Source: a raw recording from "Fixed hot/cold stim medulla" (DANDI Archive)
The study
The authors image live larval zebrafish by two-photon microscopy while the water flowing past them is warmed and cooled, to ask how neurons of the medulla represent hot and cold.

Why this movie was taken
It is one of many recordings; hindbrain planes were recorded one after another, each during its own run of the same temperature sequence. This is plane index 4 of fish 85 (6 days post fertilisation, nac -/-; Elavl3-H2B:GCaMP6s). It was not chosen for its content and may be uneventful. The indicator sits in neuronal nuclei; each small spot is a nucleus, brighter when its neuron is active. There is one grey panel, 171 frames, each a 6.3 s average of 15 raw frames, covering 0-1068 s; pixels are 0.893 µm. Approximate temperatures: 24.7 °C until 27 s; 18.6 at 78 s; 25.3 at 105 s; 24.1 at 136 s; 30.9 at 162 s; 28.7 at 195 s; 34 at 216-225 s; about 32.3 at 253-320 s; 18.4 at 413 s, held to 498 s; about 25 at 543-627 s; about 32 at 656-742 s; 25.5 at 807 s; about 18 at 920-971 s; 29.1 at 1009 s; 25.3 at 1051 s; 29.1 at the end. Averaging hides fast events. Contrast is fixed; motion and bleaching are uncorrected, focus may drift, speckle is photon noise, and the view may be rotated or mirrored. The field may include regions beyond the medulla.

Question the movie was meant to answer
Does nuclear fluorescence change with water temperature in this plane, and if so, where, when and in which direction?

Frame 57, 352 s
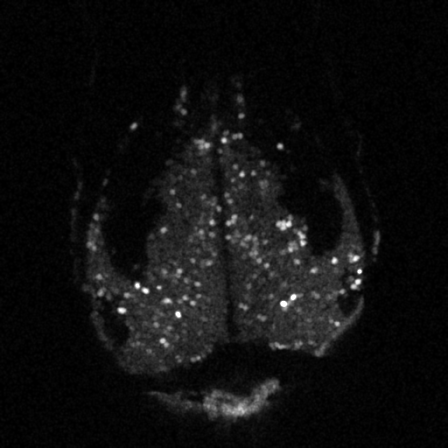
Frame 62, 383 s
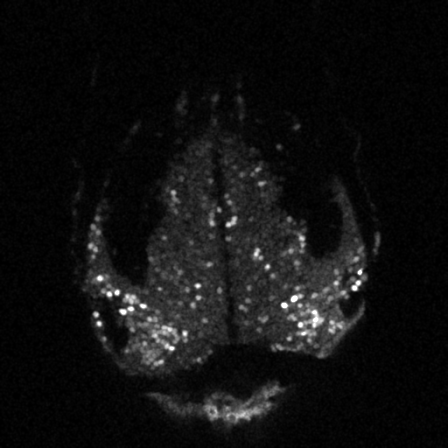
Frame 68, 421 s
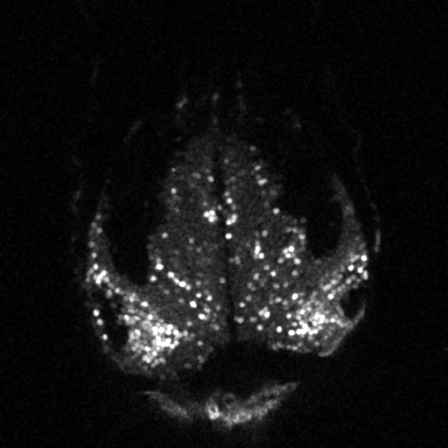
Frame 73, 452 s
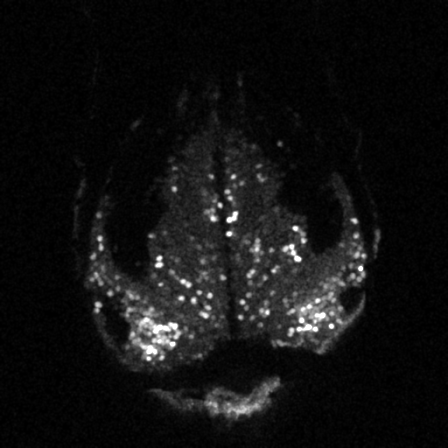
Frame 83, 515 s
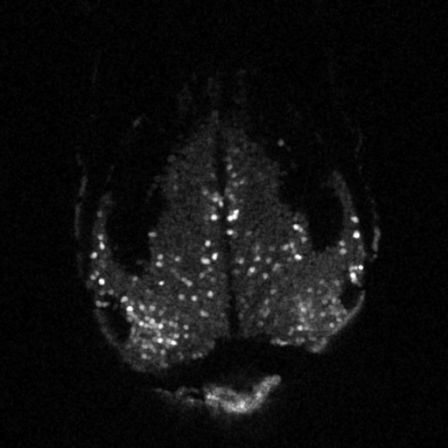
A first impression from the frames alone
Several nuclei along the oblique row may respond at both thermal extremes. Frames: by eye, several nuclei bright in warmth at 239 s lie within about one nuclear width of nuclei bright in cold at 427 s; the cold row returns at 942 s. The row is dim at intermediate temperature (364-383 s and 578-609 s). Other band nuclei are warm-only, so the territory seems mixed. Inference: a U-shaped response could represent departure from preferred temperature, or swim drive common to both extremes. Cold-only and warm-only cells packed in the same stripe, aligned by drift, could look the same.

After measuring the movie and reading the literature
Some hindbrain neurons respond to both heat and cold
In one young zebrafish, 20 of 55 nuclei in two mirrored slanting rows of the hindbrain were brighter in both hot (about 32 °C) and cold (about 18 °C) water than near 25 °C, most probably because the same neurons respond to both, although drift in focal depth could not be fully excluded.

One limit first: the test that would prove single-cell identity, following each nucleus in depth, cannot be run on this single-plane movie, and focal plane and temperature change together. A regression on plane similarity explains the trace as well without temperature as with it; its templates are circular, so it decides nothing.

What is seen supports the first reader's observation, and it is bilateral. After alignment, a constellation of nuclei is bright in both hot holds and again in both cold holds, with low signal near 25 °C and a dip during each long cooling ramp. Of 55 nuclei in the two rows, 20 respond at both extremes, against 6 of 210 elsewhere, beside 6 hot-only and 8 cold-only row cells. On first-hot and first-cold epochs not used to select them, 14 of the 20 again exceed neutral. The neutral frames there are displaced in depth, and cold-only row cells often brighten in the first hot peak too, so the classes grade into each other.

Are they the same cells? With rigid alignment alone, 8 of 17 hot nuclei on the left and 11 of 18 on the right coincide with a cold nucleus. Sliding one map along the row gives about 2.6, never above 5. Unrelated cells stacked in depth should match only at that rate. Ordered columns of hot and cold cells could still do it, and hot-cold centroid offsets (median about 0.8 px, against 0.15 within a condition) leave room for that.

Could processing of the raw data produce it? Averaging over 6.3 s and 0.8 px smoothing hide fast events and could blend touching nuclei; the optical section could blend stacked ones. Fixed contrast clips peaks. None would by itself make a spot bright in two separated conditions and dim between. Uncorrected focus drift is the remaining risk.

Three of five other movies, including both other fish, have hot/cold coincidence above every shifted null; two do not. None shows a dense row, their depths differ, and both-extreme cells there are no commoner than independent responses predict. The row claim therefore rests on one plane of one fish.

Cause is untested. Departure from preferred temperature, arousal and swim drive would look alike without a tail record. Fluctuations shared with cold-only cells hint at a common influence, on few frames.

No source paper was found. The nearest paper opened describes fly neurons that answer both heating and cooling, transiently and by rate, and cites mammalian examples. I rate this a fairly well-supported new case of a known kind.

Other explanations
1. Different hot and cold nuclei stacked in depth, each brought into view by temperature-linked focus drift. For: hot, neutral and cold planes differ, centroid offsets reach 1.76 px, and plane scores fit the trace. Against: unrelated stacked nuclei should match at the shifted-map rate (about 2.6), not 8 of 17 and 11 of 18. Vertical columns of hot above cold cells would escape this test. About 15%.

2. Constant nuclei leaving focus. Against: others should enter equally bright, but the left row has 17-21 bright nuclei in hot and cold holds and 6-11 in neutral epochs. Less clear on the right (19-22, 17 and 20 in extremes; 8-13 in neutral holds but 17 at 352-372 s). About 3%.

3. Local registration forcing matches. Against: rigid-only gives 8 of 17 and 11 of 18. About 1%.

4. Real U-shaped signal from movement, arousal or stress rather than thermal coding; a rival to the meaning only. For: within holds the strict mean co-varies with cold-only cells (r 0.63-0.93, 8-12 frames each); left and right agree in hot holds (0.71, 0.64) but not cold (0.22, -0.03). Image-shift speed: -0.08 overall but -0.57 to 0.55 within holds, a poor proxy. No tail record. About 40%.

5. Rate-of-change response. Against: sustained in holds, r -0.22 with |dT/dt|; cold responses do decline in the hold. About 5%.

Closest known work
Nearest opened: PMC10624821. Drosophila second-order thermosensory neurons (TPN-III) and their targets respond to both heating and cooling; it says cells responding to both have been found in the mammalian thermosensory system, citing Ran 2016 and Yarmolinsky 2016 (not opened). Same: one neuron driven by both thermal directions. Differs: TPN-III responses are transient, rate-driven and largely independent of absolute temperature. Left as new, at most: sustained both-extreme responses in larval zebrafish hindbrain, concentrated in bilateral rows (one plane, one fish).
PMC5025543 (opened): heat (33 °C) and cold (18 °C) both enhance dark avoidance in larval zebrafish. Behaviour only.
PMC13376501 and PMC13583002 (opened): zebrafish imaging; the passages shown contain no thermal-tuning result.
Zebrafish heat and thermal-homeostasis imaging papers recalled from memory are leads only; two guessed ids were not in the collection.

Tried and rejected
Regression with plane-similarity covariates: |T-25| adds nothing, but the templates are the same epochs, so it is circular. The r = 0.88 of the strict mean with |T-25| is inflated by selection; on largely held-out frames the per-cell median is 0.62, with 18 of 26 above 0.5 against 34 of 239 other cells. Whole-field co-occurrence of hot and cold responses: not significant. Image-shift speed as a swim proxy: uninformative with 6.3 s averages. The 543-627 s period as sole baseline: rejected because the plane is displaced (similarity 0.42-0.62 to the first cold hold). Saturation: up to 516 pixels of the central region clip in sampled cold frames, which flattens peaks but cannot create a second peak.

